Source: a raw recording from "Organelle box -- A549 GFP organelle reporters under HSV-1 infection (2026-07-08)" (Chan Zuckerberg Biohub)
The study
Live A549 human lung adenocarcinoma cells, each well carrying one GFP-tagged organelle marker (SEC61B, TOMM20, TOMM70, PEX3 or ATP1B3), are left uninfected or infected with mCherry-tagged herpes simplex virus 1 (HSV-1) at MOI 3 and imaged on a spinning-disk confocal.

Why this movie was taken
It is one of 32 infected fields (wells B2, C2) with this marker, beside 18 uninfected fields (wells A2, D2); nobody chose it for what it shows. This is well C2. Top left: GFP-TOMM20, mitochondrial outer membrane, a maximum projection that may not span the cells' whole depth. Top right: label-free phase, one plane. Bottom left: the virus's mCherry, which fills infected cells, one plane. Bottom right: Hoechst (DNA), one plane. Seven frames, at 0, 3, 6, 9, 12, 15 and 18 h after virus was added; 0.351 µm per pixel. Fluorescence is shown at gamma 0.7 with fixed contrast; the brightest parts can saturate. Bleaching, drift and focus are uncorrected. Cells can move, divide or detach unseen between frames. Fields of one well may overlap and are not independent replicates.

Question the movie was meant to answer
What, if anything, happens to the mitochondria, nuclei, cell shape and viral mCherry signal over 18 h after virus is added?

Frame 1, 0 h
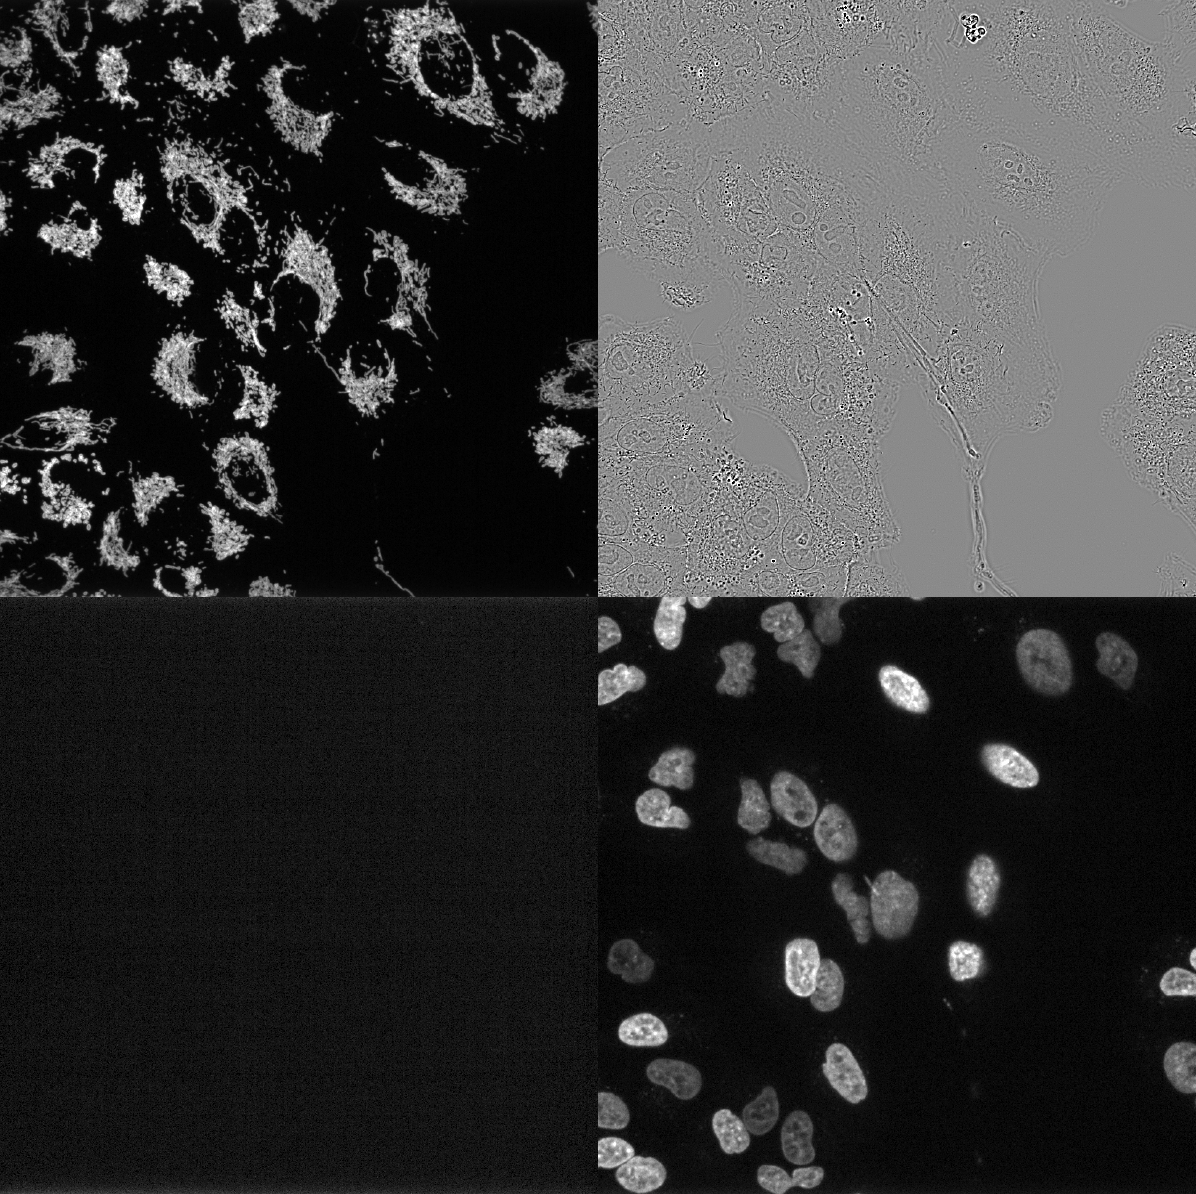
These A549 cells, flattened epithelial-type tumour cells, have just met HSV-1, and nothing here yet shows that the virus is expressing its genes. The mCherry panel is at background, as expected if the reporter must be made from viral genomes after they reach the nucleus; particles bound or entering would probably go unseen.

GFP-TOMM20, part of the import receptor for mitochondrial proteins, outlines the outer membrane. In most cells the mitochondria form dense tubular networks, often crescents against one side of the nucleus, with short pieces scattered outward. Fusion, fission and microtubule transport normally maintain this layout. Mitochondria also lie along the long, thin process crossing the cell-free gap, consistent with transport into it. The population is already mixed: two neighbouring cells near the lower-left edge have swollen, round mitochondria, probably pre-existing stress, since uninfected fields also contain occasional cells like this. Fragmentation alone will therefore not prove infection.

Phase shows spread, mostly adherent cells with granular cytoplasm and visible nucleoli. Hoechst shows interphase nuclei, oval to lobed, with textured chromatin and no clear mitosis.

HSV-1 replicates its DNA in the nucleus, and in other work its replication compartments displace host chromatin while infection alters mitochondria and rounds cells. The experiment tests whether such changes accompany mCherry here.

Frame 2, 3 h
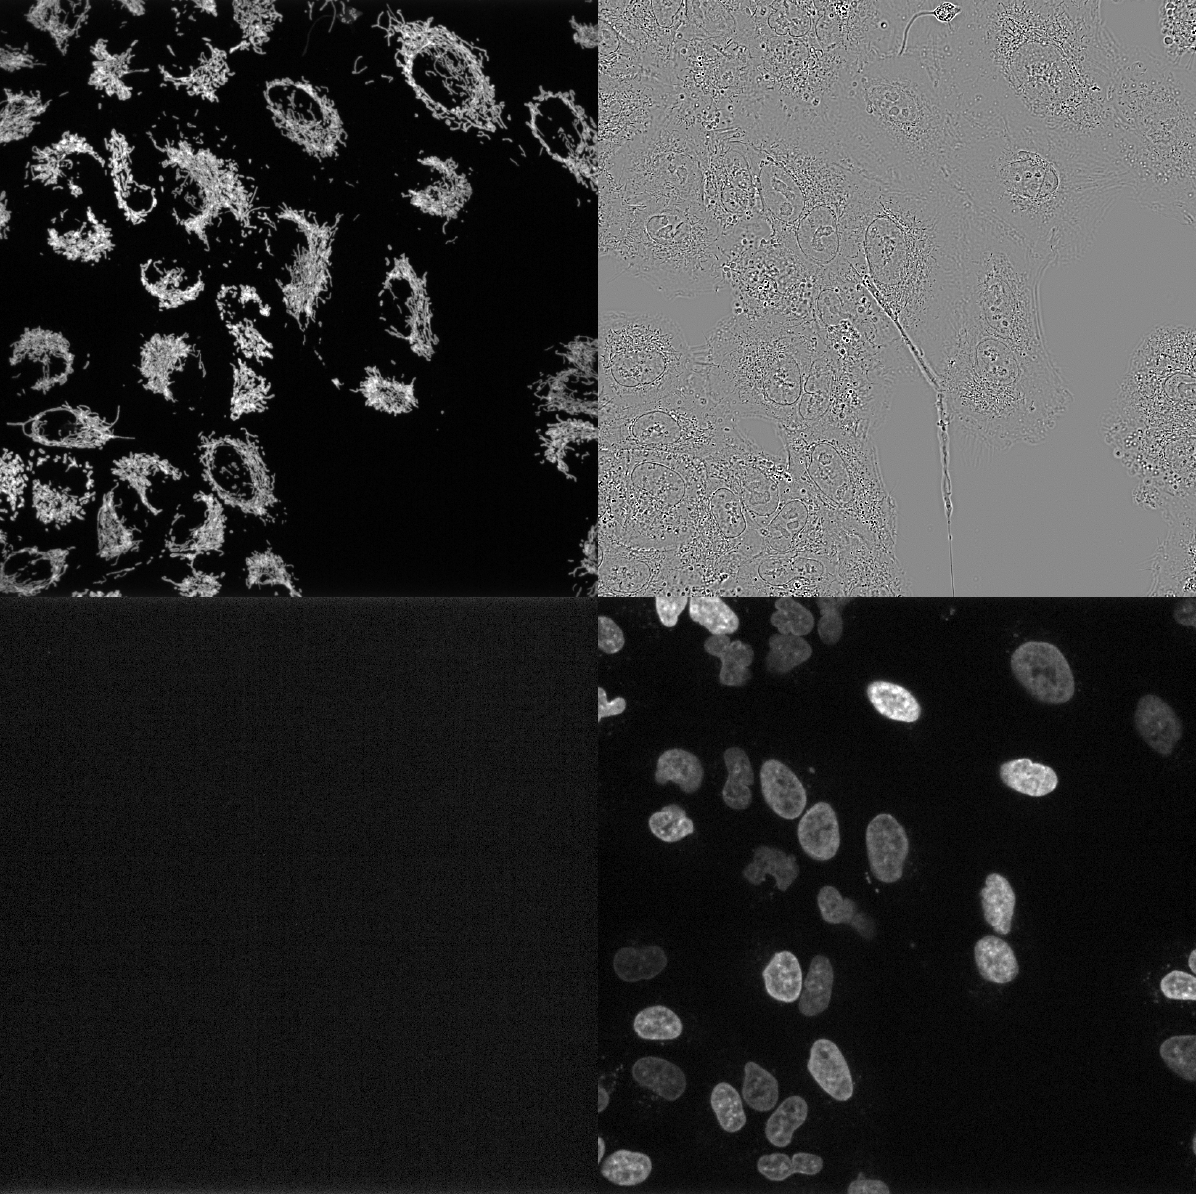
Any infection is still silent at the level of the reporter: mCherry remains at background in every cell. In other work, HSV-1 makes its first transcripts within a few hours of entry, but here the reporter's promoter is not stated and mCherry must also accumulate and mature, so dark cells cannot be called uninfected.

The cells mainly look motile and healthy. Neighbours shift, nuclei turn and change outline, and two at the edge of the gap now lie end to end. Chromatin stays textured, with no consistent emptying or rim. TOMM20-marked mitochondria remain tubular but are rearranged, with some one-sided clusters now forming fuller rings around the nucleus, as ordinary transport and cell movement could produce. The swollen mitochondria near the lower-left edge persist without obvious spread.

The long process crossing the gap has straightened and thinned, and its far mitochondria are no longer visible. They probably moved away as it was remodelled or stretched, though they could have left the field. Nothing here points specifically to virus.

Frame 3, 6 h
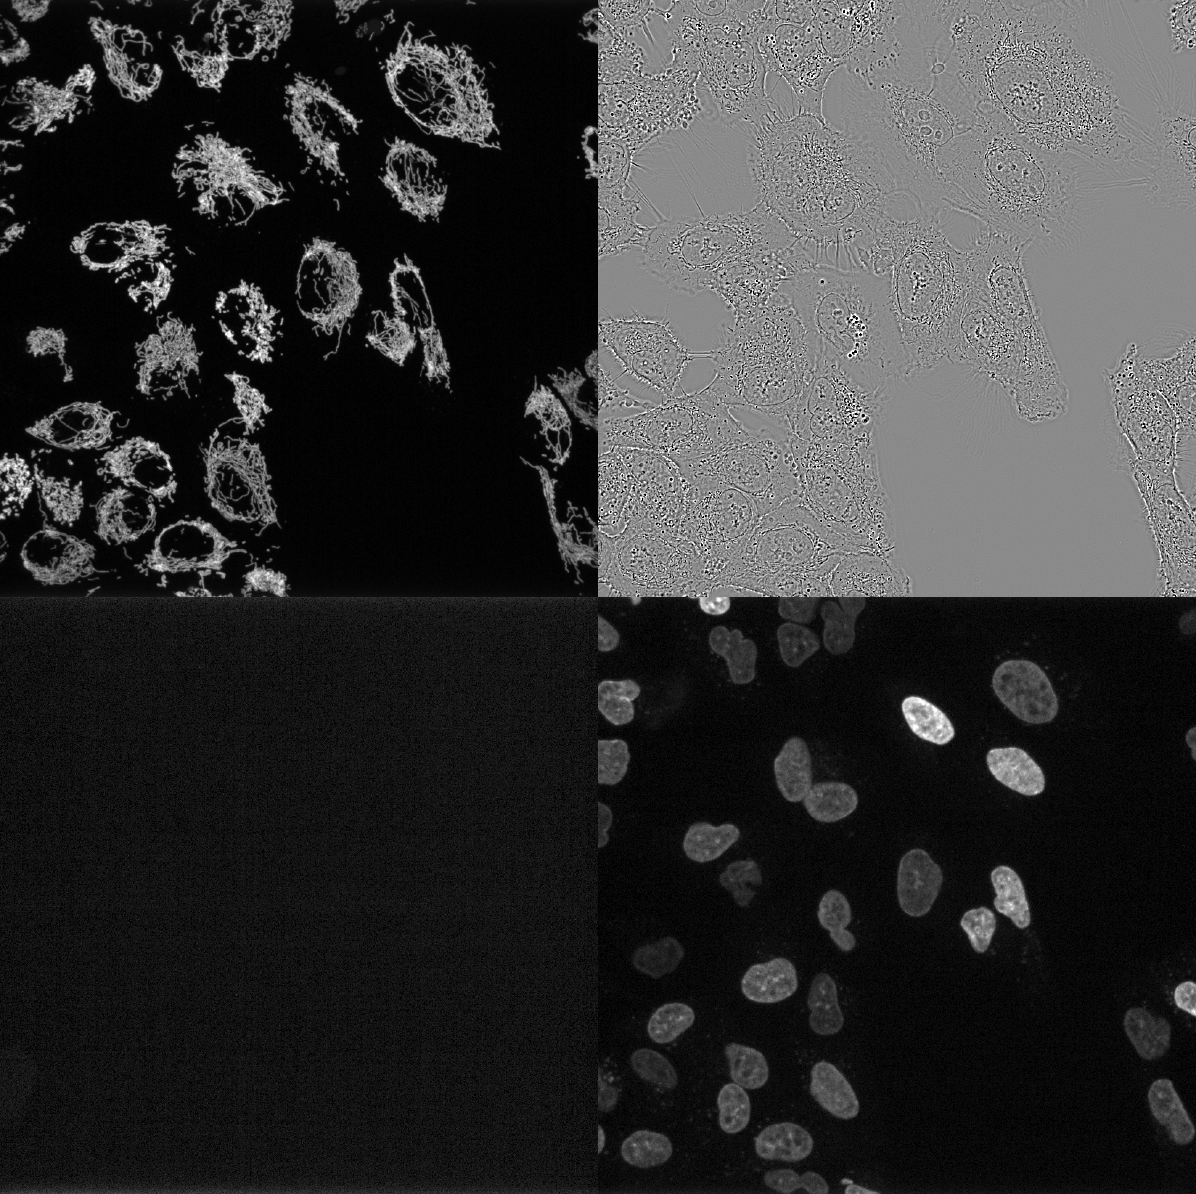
The cells have pulled in their margins and reorganised their mitochondria, while viral reporter expression is at most just starting. mCherry stays at background except for a very faint patch at the lower-left edge. It overlaps the edge cell with clumped, rounded mitochondria, but the swelling there was present from the start, so it cannot be credited to virus.

Elsewhere TOMM20 marks longer, more separate tubules, many forming cages around nuclei with threads crossing over them. This suggests elongation and redistribution, probably through fusion and microtubule transport, although thinner crowding or focus may make the tubules look clearer. Uninfected cells at this time mostly keep dense crescents. One central cell keeps short, clumped mitochondria beside large phase-dense vesicles.

Phase shows gaps opened between neighbours, bridged by thin retraction fibres, and the long process is gone. Cell-covered area falls from about 77% to 70% of the field since 3 h, whereas three uninfected fields spread further into their gaps. The contraction therefore belongs to the infected condition rather than to ordinary migration, and begins before almost any cell reports viral expression; loosened adhesion or actomyosin tension could produce it, but neither is marked. Nuclei remain interphase, without obvious chromatin margination.

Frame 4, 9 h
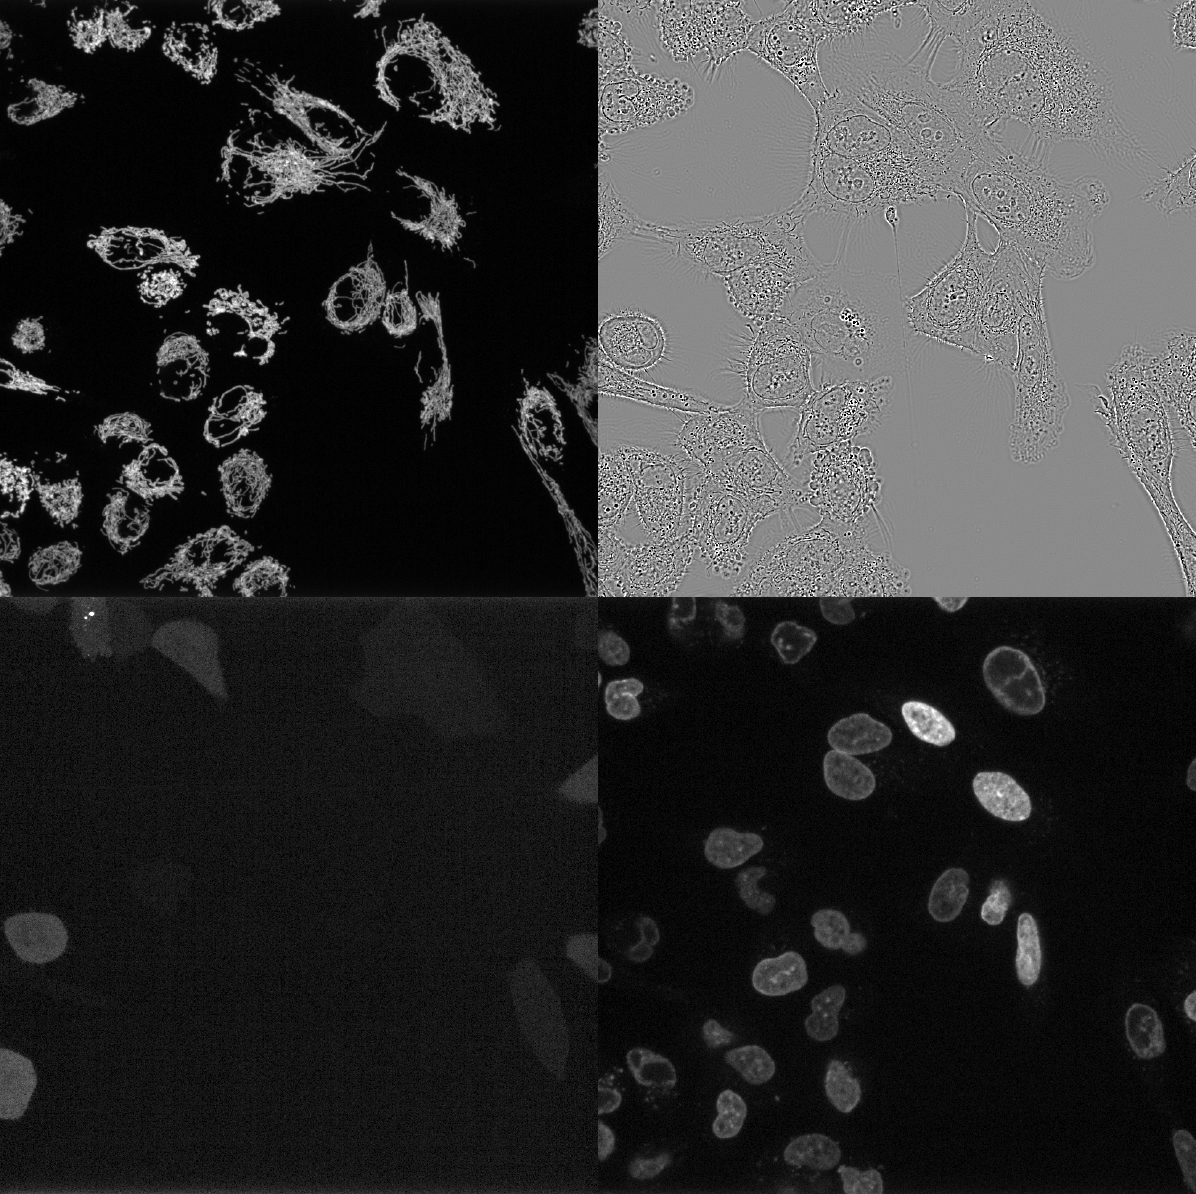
Infection has become visible in a subset of cells, with reporter expression and remodelled nuclei often but not always coinciding. The faint 6 h patch at the lower-left edge was a real early expresser, now among the strongest; others are dimmer, so timing or dose probably varies. In other work at MOI 5, onset differed by more than 3 h between cells (PMC5671993).

Several mCherry-positive cells, including the large upper cell and the elongated one across the gap, now have Hoechst-poor nuclear interiors with chromatin at the rim or in strands. This fits viral replication compartments displacing host chromatin, though no viral DNA or protein is marked. The two signs can separate: the swollen-mitochondria cell beside the strong early expresser has an emptied, rimmed nucleus but no detectable mCherry, while the lower cell of the left-central pair glows faintly with its chromatin still unemptied. Most other reporter-negative nuclei stay textured.

One positive cell at the left margin has rounded, leaving retraction fibres and a compact mitochondrial cluster. Yet the large upper cell retains long tubules, so TOMM20 shows no uniform fragmentation accompanying expression. Reporter-negative cells also contract, or extend long radiating mitochondria; some are probably infected but still dark.

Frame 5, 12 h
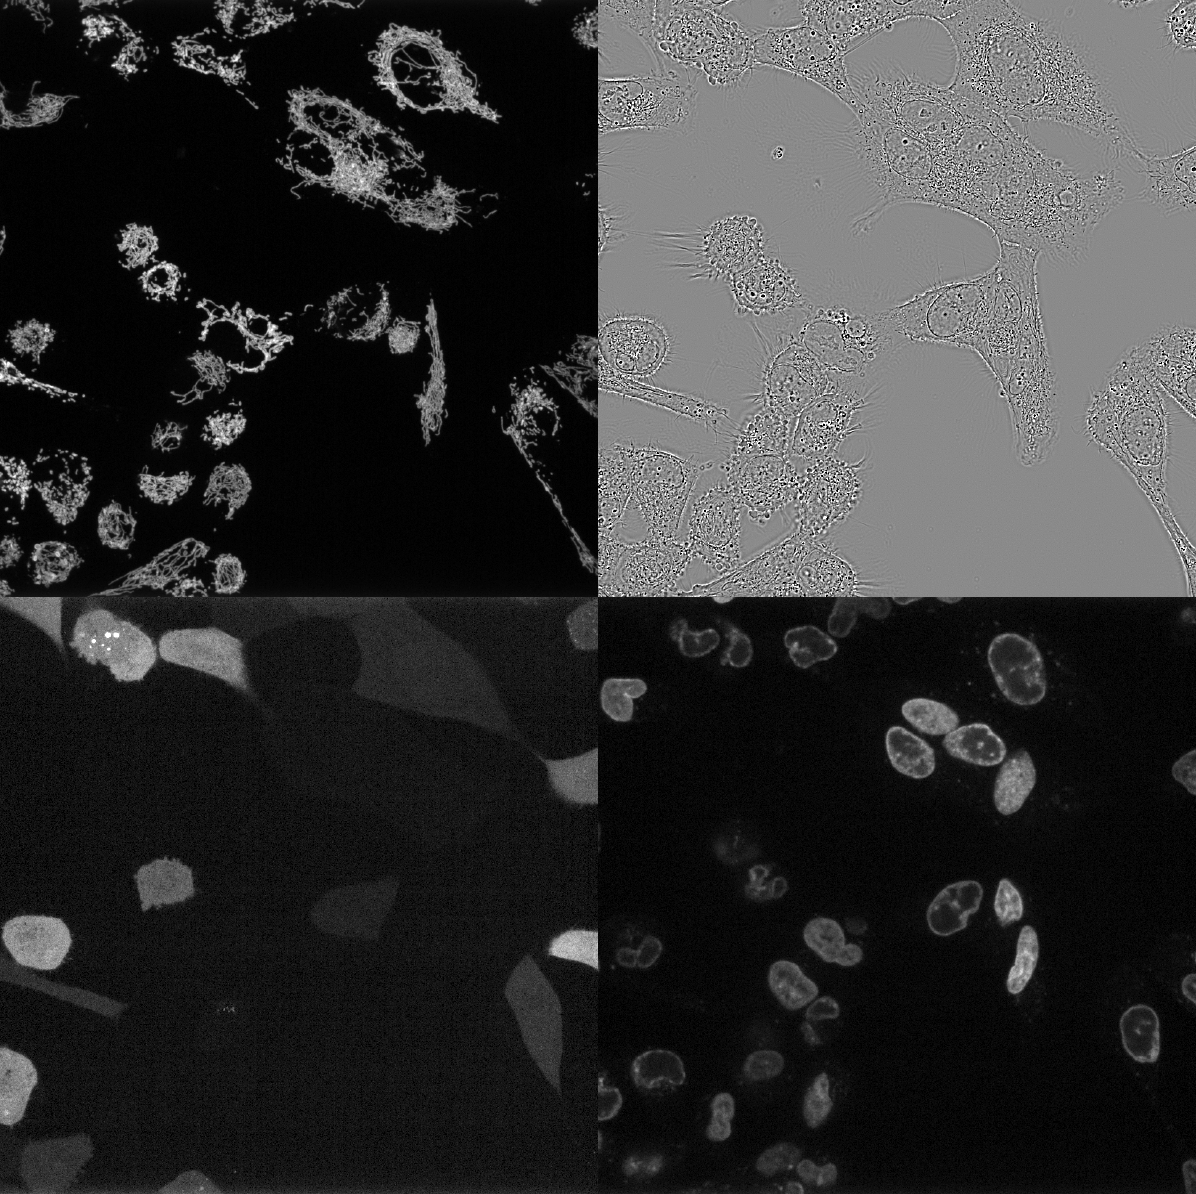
Infection is spreading through its expression programme: established mCherry cells brighten and new ones switch on, still unevenly, as staggered timing or dose would produce. The round-nucleus cell at the edge of the gap, reporter-dark at 9 h, now expresses weakly, its chromatin has moved from an even fill to rim and strands, and its long mitochondrial cage has broken into short, scattered pieces. This fits viral compartment growth with altered fission-fusion balance or transport, though neither is marked. Its reporter-dark elongated neighbour keeps long tubules.

The upper cluster has drawn together. A very faint mCherry glow now spans its four nuclei at nearly one level, with no internal border, although at 9 h their mitochondria lay in three separate networks. Cytoplasm may already be shared, through cell fusion or an older multinucleate cell. Two of these nuclei have cleared interiors, rims and bright chromatin spots; two stay textured. The swollen-mitochondria cell at lower left also keeps its emptied nucleus without mCherry, so dark cells may be infected.

Mitochondrial fate still varies: the large upper positive cell retains tubules. In the left-central pair, the lower cell is strongly positive and compact, whereas its reporter-dark partner has rounded onto retraction fibres with its nucleus blurred, perhaps lifted out of the imaged plane.

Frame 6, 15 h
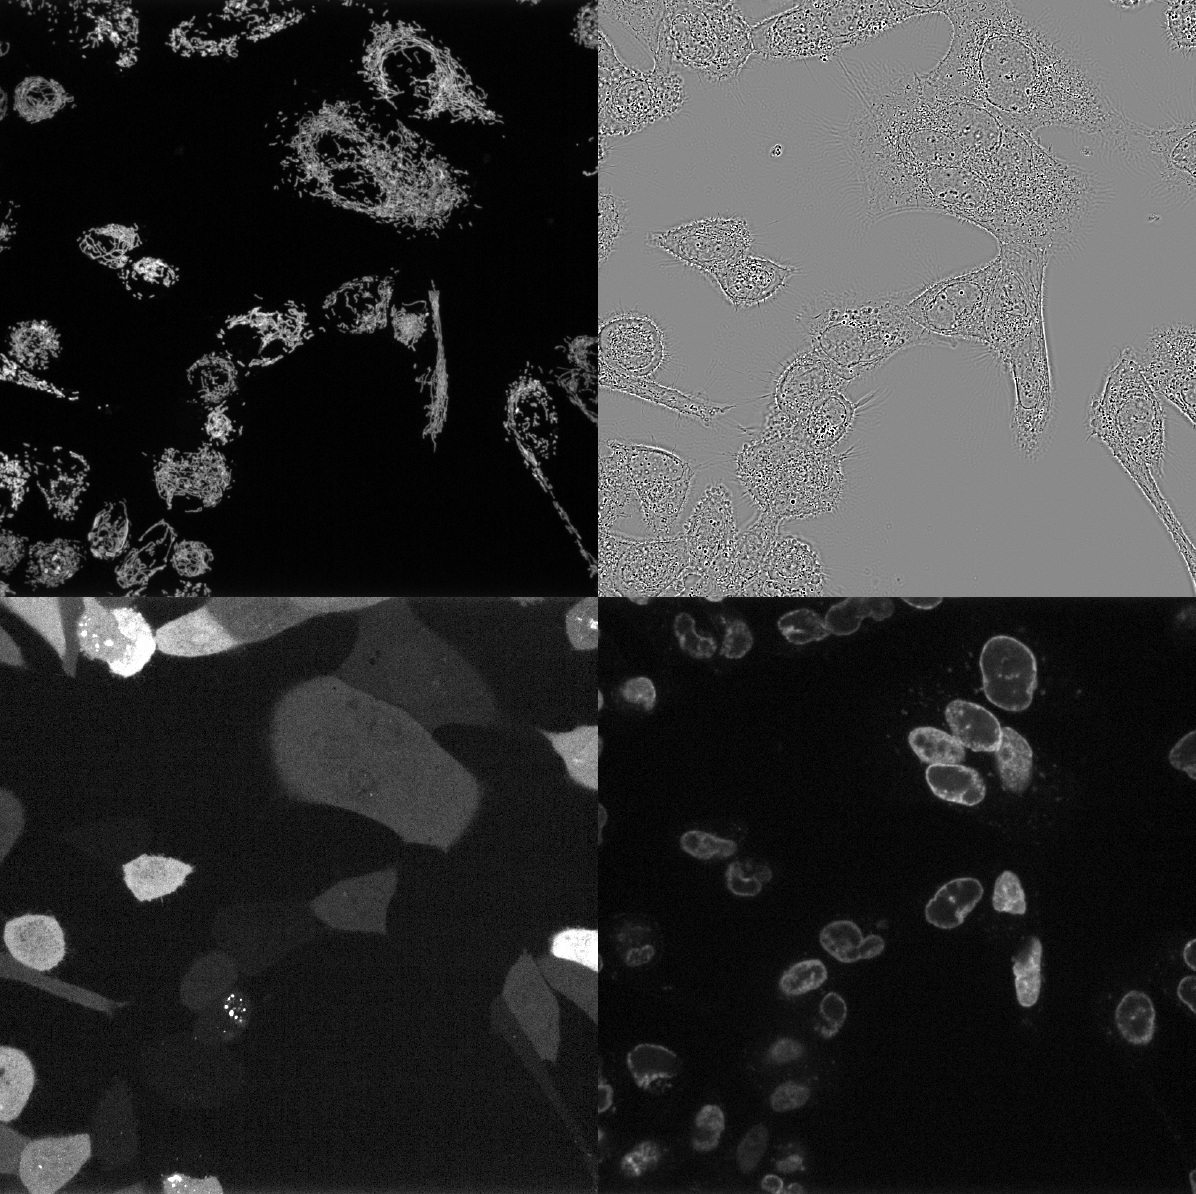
Reporter expression spreads further, and the upper cluster brightens sharply as one compartment. The faint shared glow of 12 h is now a clear, nearly even mCherry level across four gathered nuclei, and their mitochondria intermingle. This strengthens the case for shared cytoplasm; HSV-1 glycoproteins can cause cell fusion in other work (PMC10892784), but two of the nuclei have sat together since the start and may come from a binucleate cell. Two nuclei have cleared interiors and chromatin rims while two stay textured. In the lower central chain, two cell bodies distinct at 12 h now look like one, with two nuclei, merged mitochondria and even, faint mCherry: a second possible fusion, unless they overlap.

Mitochondria in the upper cluster have become mostly short rods, consistent with later fission or reduced fusion. The large upper positive cell has begun to shorten but keeps tubules around its nucleus. The round-nucleus cell stays fragmented. The elongated reporter-dark cell keeps long tubules and textured chromatin.

In the left-central pair, the rounded partner has re-spread, so its rounding was reversible; it now expresses faintly, with chromatin-poor patches opening in its nucleus. Other central-chain cells begin expressing faintly; bright puncta in one, first seen at 12 h, could be lysosomal mCherry or autofluorescence.

